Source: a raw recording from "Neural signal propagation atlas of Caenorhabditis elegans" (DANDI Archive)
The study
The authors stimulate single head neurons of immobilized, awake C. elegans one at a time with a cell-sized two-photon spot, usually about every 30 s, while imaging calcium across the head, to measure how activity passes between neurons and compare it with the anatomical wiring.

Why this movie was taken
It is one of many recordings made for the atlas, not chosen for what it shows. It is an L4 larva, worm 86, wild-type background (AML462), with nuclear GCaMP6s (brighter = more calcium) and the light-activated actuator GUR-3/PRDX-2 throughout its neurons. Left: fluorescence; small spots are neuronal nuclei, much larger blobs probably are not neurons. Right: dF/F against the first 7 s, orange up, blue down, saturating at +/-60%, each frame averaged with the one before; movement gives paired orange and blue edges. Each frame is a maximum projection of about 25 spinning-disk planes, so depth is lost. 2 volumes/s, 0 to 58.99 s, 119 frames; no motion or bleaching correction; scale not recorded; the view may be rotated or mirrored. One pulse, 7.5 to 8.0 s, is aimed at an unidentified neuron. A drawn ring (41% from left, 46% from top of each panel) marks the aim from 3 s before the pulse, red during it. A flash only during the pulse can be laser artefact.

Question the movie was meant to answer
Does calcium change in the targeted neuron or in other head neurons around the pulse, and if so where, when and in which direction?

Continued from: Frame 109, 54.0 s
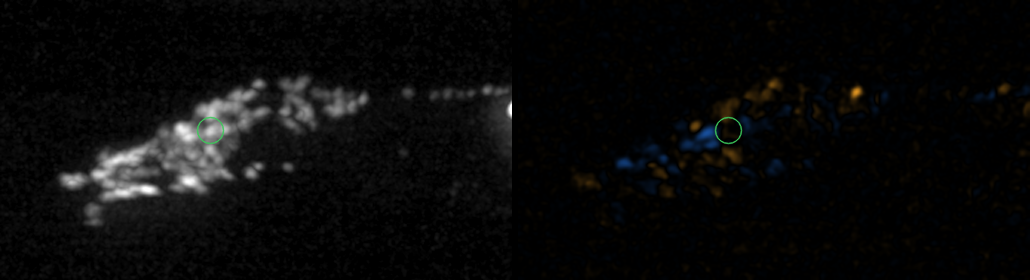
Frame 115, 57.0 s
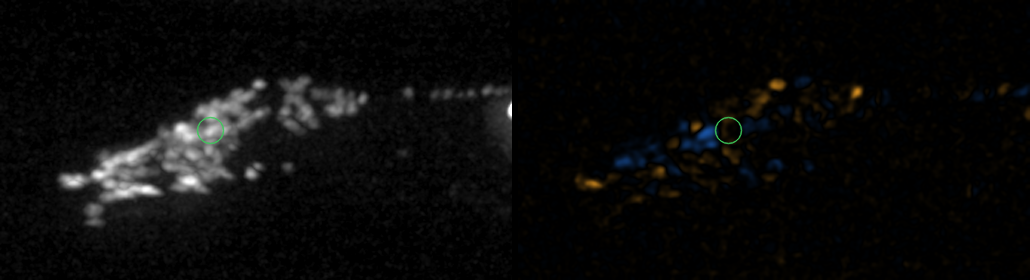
The head network still shows no coordinated response, and most of the late fast change probably comes from another tissue shift. The ventral rear-edge nucleus dips at 55.5 s and by 56.5-57.0 s has regained a strong, compact rise, with a dip now forming just behind it. That pairing is what a displaced nucleus would give, so movement explains the swing, if not the longer elevation beneath it. Over the same interval the patch beside the target, away from the cord, shrinks from its 54.0 s flare, and a nucleus at the nose end rises to about 30% above its start while the bright nucleus just behind it stays about 30% below. Neighbouring opposite changes of that kind could be a slow shift of the nose tissue as easily as activity.

The posterior-cluster neuron keeps its compact rise throughout, only slightly weaker at 57.0 s. More than thirty seconds of climb and elevation still favours sustained, probably spontaneous activity, though a fixed displacement cannot be excluded.

The neuron at the target spot retains only a trace of signal, with no second response. Weak dips persist among the set-apart nuclei, and the very bright nucleus remains at its lower level; neither is clear inhibition.

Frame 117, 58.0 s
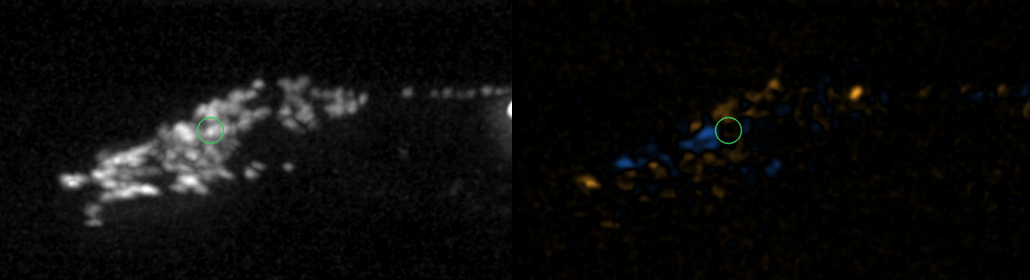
The head network stays quiet as the recording nears its end. The ventral rear-edge nucleus loses strength over this second as the dip just behind it disappears. A nucleus sliding back toward its reference position would do both, so this swing is unlikely to be calcium, whatever underlies its longer elevation.

The posterior-cluster neuron is compact and slightly stronger again, reversing its small weakening at 57.0 s. It still fits sustained, probably spontaneous activity, though a fixed displacement cannot be excluded.

The set-apart nuclei change in opposite ways: the pair nearer the ganglia dims in the fluorescence, its cord-facing member keeping a compact dip, while the one farther back brightens. A change of depth explains this more simply than selective inhibition 50 seconds after the pulse.

The neuron at the target spot looks sharper, but its ring still holds only a trace of dF/F, so there is no second response. The patch on its cord-facing side strengthens, as it did in an earlier shift. The very bright nucleus stays at its lower level, and the nucleus at the nose end stays raised.

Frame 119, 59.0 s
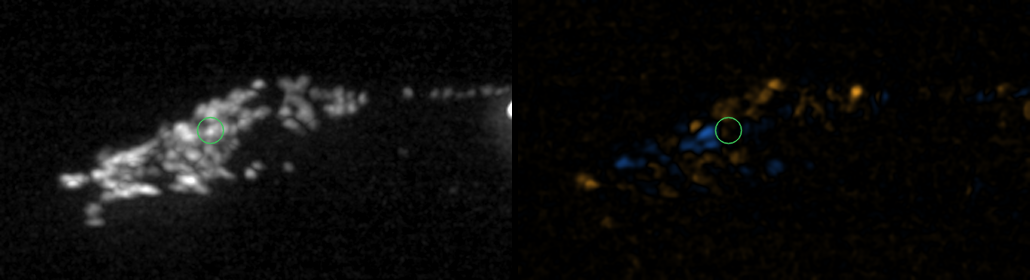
The head network ends without a coordinated response, and the tissue is still shifting. The ventral rear-edge nucleus regains a broader rise along its neighbours from 58.5 s, and the set-apart nucleus farther back dims again, undoing its recent brightening.

The posterior-cluster neuron ends strongly raised, at over twice its starting brightness, with a small dip just behind it. Movement contributes to its swings, but its long climb amid nearly constant neighbours probably includes spontaneous calcium entry.

The neuron at the target spot retains only a trace of dF/F. Overall, the best candidate for an evoked response is the rise at the spot's edge, starting about 10.5 s, strong from 12 s, fading from about 18-20 s and largely over by 30 s, with a weaker, slower rise at the spot's centre. Because the edge nucleus lies about a nuclear diameter from the flash, it may be a neighbour, driven or partly hit, rather than the targeted cell, and one trial cannot exclude spontaneous activity. No other neuron shows convincing excitation or inhibition tied to the pulse. The very bright nucleus dimmed smoothly to about 35 s, but its fall began before the light, so it was probably losing calcium on its own.

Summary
Head neurons of C. elegans exchange signals through synapses, gap junctions and neuropeptides. Depolarization admits calcium, which nuclear GCaMP6s reports with a lag. Before the pulse the ganglia were mostly quiet, but a set-apart nucleus was rising and the very bright nucleus had begun to dim on its rear flank. The pulse (7.5-8.0 s) gave a one-volume jump at the aim point, probably laser-excited fluorescence. A compact nucleus at the spot's edge rose from about 10.5 s, reached about 80% at 12-14 s, held near 60% to about 18 s and had largely recovered by 30 s. The nucleus at the spot's centre rose more weakly, to 25-30% by about 20 s, then faded. The set-apart nucleus returned near baseline by about 28-30 s. The very bright nucleus fell smoothly until about 35 s and then levelled, at least a fifth down in its core and about a third on its flank. A posterior-cluster nucleus climbed from about 20 s to over twice its starting brightness. Most fast changes were shared between distant cells or reversed within a second, as movement in depth would produce.

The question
Partly answered. Calcium rose at the target spot about 3 s after the pulse began. The strongest rise was in a nucleus about one nuclear diameter from the centre of the flash, so it may be a neighbour, driven or partly hit, rather than the targeted cell; the weaker, slower rise at the centre may be the target. The delay does not decide, since aimed-at neurons in other recordings of this dataset also rise one to several seconds after the flash. The clearest decrease, in the very bright nucleus, began before the pulse and shows no step at it, so evoked inhibition is not supported. A small nucleus on its noseward-ventral flank rose by 15-20% from about 8 s and by about 35% at 18 s, then stayed level; that timing is suggestive, but depth change cannot be excluded. The posterior-cluster and ventral rear-edge rises were gradual and late. One trial does not establish signal propagation.

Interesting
1. The response at the target spot started late and outlasted a half-second pulse by over ten seconds, and edge and centre followed different time courses. In I2 neurons, GUR-3 and PRDX-2 are jointly needed for the hydrogen peroxide response [PMC9521893], so a lingering oxidant signal could sustain the rise, as could the neuron's own conductances. I am fairly sure of the rise and unsure which cell made it. Repeat pulses, shift the aim between the two nuclei, read single planes instead of a projection, and compare with worms lacking the actuator.

2. The very bright nucleus dims while the typical nucleus keeps its brightness, so uniform bleaching is not the cause, and sideways displacement explains little of it. A neuron slowly losing calcium on its own is likeliest, with moderate confidence; depth drift remains possible. Its core is clipped in the fluorescence early on, so the true fall is larger than it looks. Track it in 3D with a calcium-insensitive red marker, with and without stimulation.

3. The set-apart nucleus rose before the pulse and the posterior-cluster nucleus climbed for about forty seconds while its neighbours barely changed, suggesting slow spontaneous activity. I am moderately sure of both. Late in the recording a bright nucleus just behind the nose faded by about 30% as the nose end brightened, which could be tissue shift. Long unstimulated recordings with motion correction and NeuroPAL identification would test whether these cells belong to known brain-state circuits.

